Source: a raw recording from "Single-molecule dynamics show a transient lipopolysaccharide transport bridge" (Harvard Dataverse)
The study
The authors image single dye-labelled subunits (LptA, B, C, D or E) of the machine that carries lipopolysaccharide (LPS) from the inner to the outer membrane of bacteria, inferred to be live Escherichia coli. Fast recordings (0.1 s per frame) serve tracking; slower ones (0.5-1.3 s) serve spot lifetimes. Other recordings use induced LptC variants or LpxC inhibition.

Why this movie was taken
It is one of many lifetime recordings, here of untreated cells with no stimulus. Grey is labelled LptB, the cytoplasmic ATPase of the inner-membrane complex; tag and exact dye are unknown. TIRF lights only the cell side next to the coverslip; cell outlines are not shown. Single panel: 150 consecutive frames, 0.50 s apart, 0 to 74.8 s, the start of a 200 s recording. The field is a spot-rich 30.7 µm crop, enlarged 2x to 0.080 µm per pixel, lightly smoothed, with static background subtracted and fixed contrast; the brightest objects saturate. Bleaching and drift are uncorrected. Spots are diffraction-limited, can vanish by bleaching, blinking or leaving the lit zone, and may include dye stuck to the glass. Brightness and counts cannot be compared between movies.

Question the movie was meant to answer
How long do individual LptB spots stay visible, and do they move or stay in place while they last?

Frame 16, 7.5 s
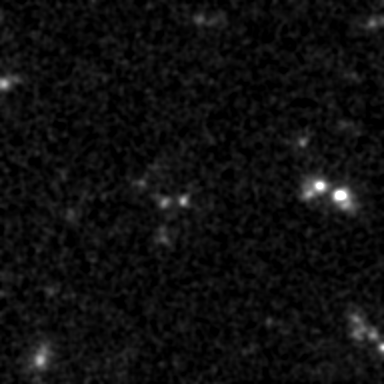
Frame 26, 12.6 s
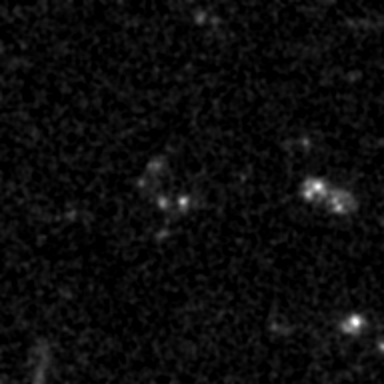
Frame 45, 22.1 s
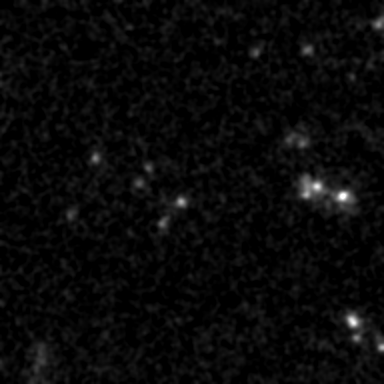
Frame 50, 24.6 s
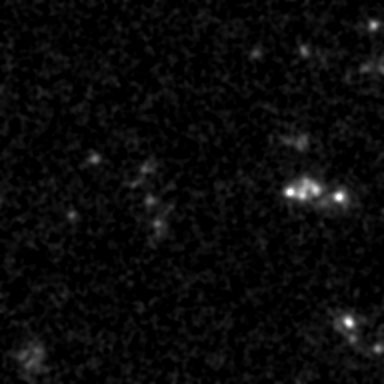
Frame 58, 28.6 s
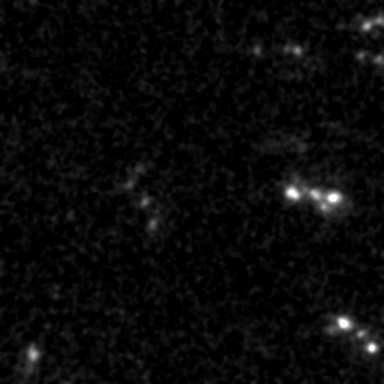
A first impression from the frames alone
A weak LptB pair keeps its spacing for tens of seconds while its cell slides more than 1 µm. Seen: one weak LptB spot is at the same place in the cell from about 6 s, and a second is clear beside it from about 14 s. In nearly every sampled frame to about 48 s, both are present with almost the same separation and direction. They move together by about 1.3 µm as the cells slide. The notes call the one that sharpens at 47.2 s a new hold condensing from haze, yet a weak spot had marked that site for about 40 s. Inference: these are two long-lived anchor points in one cell or in two adjoining cells. The 47.2 s event could then be a second LptB joining an occupied site, or a dimmed dye recovering. Because the pair moves with the cell, it is better evidence for cell-anchored holds than any spot judged only after the slide ended.

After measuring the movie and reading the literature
Two faint LptB spots ride a sliding cell
Two faint spots of a bacterial lipid-transport protein stayed about 1.46 µm apart for 32 seconds while the cells slid more than a micrometre over the glass, so these spots were fixed to the cells and not to the glass.

Three tests could not be run: no unlabelled or free-dye control tells envelope-bound LptB from dye stuck to the cell; no other opened movie has a slide (0 of 5); and the source paper could not be read.

LptB is the cytoplasmic ATPase of the machine that moves lipopolysaccharide outward. Are faint LptB spots that stay put held by the cell, or are they dye on the glass? An accidental slide answers this for one pair. From about frame 45 to 70 the cells move left by about 1 µm. Of 9 linked tracks spanning the slide, 8 moved with it and 1 stayed. A second fixed spot, seen through the early part, also stayed.

A and B moved. In frames 30-94 their separation is 1.46 ± 0.08 µm and their direction 56.9 ± 2.8°; 0 of 65 frames deviate by more than 0.3 µm, while A travels 1.38 and B 1.26 µm. None of 200 empty paths with the same motion gave a comparable signal. The pair is therefore fixed to the cells. It starts later than the reader said: before about frame 26 the signal near B is intermittent and the spacing wanders.

Motion-corrected averages suggest rods in a zigzag, with A at the corner of two rods and B along one. Cell outlines are inferred from this haze. B appears at frame 26, flickers, dims somewhat, and is lost within one frame after 94. One molecule held for about 34 s is likely, not shown. A brightened by about 40% before the event, so it may be exchanging molecules or partly overlapped haze.

At 47 s the A signal steps up. Its centre moves 0.23 µm one way, then 0.36 µm the other. A free two-spot fit keeps a source at A's old place. This favours a neighbour arriving beside A over recovery of A's dye. Against it, one elongated spot fits frames 95-101 as well, and the model score prefers two spots even for controls.

Processing: smoothing and the 2x enlargement blur and correlate pixels, so sub-spot distances are soft. The fixed contrast hides no saturation at A or B. Background subtraction is static and cannot make spots that move. The crop and 75 s excerpt truncate lifetimes. Projection could place spots of two touching cells side by side, so one cell or two is open.

Long pairs occur in 5 of 5 other movies, where glass cannot be excluded. The nearest paper opened (PMC11458178) studies the purified complex. What is left is one clean, modest example.

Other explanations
1. Dye stuck to the coverslip. Against: A and B moved with the cells while two spots stayed fixed. About 3%.
2. Dye or debris stuck to the cell surface, or an aggregate at a pole. For: it would ride the cell and last long. Against: nothing decisive; no control exists in the set. About 30%.
3. A is overlapped polar haze, or a site refilled by exchanging molecules. For: A sits where two hazes meet, its width was 4.1/3.0 px in frames 30-60, and its brightness drifted up. Against: it is sharp in single frames, haze on the arms is about 20-30 against 61-70 at A, and its fluctuation matches that of static spots. About 45% for A, 10% for B.
4. B hopped to A's neighbourhood at 47 s. For: B is lost after frame 94 and an object of similar amplitude appears at frame 94. Against: B is at full brightness in frame 94 with the new source already on. One event, 15%.
5. A itself brightened and shifted, or its dye recovered. For: one elongated spot fits frames 95-101 as well as two spots do (BIC 106.8 against 107.2), and A's component fell to 51 later. Against: the 0.23 and 0.36 µm centroid shifts in opposite directions. About 20% for any one-particle account, about 5% for simple recovery in place.

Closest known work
- PMC10842706 (source paper, Törk et al. 2023): tried, could not be opened. Same proteins and lifetime question, by title and record. Differs, as far as can be told: one pair followed through a cell slide.
- Nearest paper opened: PMC11458178 (searched by keyword). Same complex (LptB2FGC) and its dynamics, but by electron spin resonance on purified protein; it cites Törk 2023. The passages returned show no live-cell holds. Left as new beside it: a live-cell example of LptB spots fixed to moving cells.
- PMC10794137: opened by keyword; structural, no tracking in the passages returned.
- PMC9972910 and PMC13742822: opened by keyword, no match.
- PMC8120034: abstract only. Static and mobile fractions of bacterial SRP proteins; same kind of behaviour, different system.

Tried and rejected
- Glass-stuck spots: rejected for A and B.
- Chance peaks along a moving path: 0 of 200 empty paths.
- Wander above 0.3 µm in unsampled frames: 0 of 65 frames in 30-94, but 61% in frames 3-25.
- Recovery of A's dye in place: not supported, because the centroid shifts. The fixed-position fit is weak evidence alone: its extra positions were chosen after seeing the event, and those components read 7-19 before it.
- Model choice by BIC: not usable. It prefers two spots even for isolated controls (59.0 against 92.3; 20.1 against 58.7), and for frames 95-101 it does not separate two spots from one elongated spot. The neighbour's distance is only known as 0.2-0.5 µm.
- B hopping to A: not favoured.
- Constant brightness as proof of single molecules: dropped, since A rose and B fell.
- Pair counts in other movies as proof of cell anchoring: dropped, no slide there.

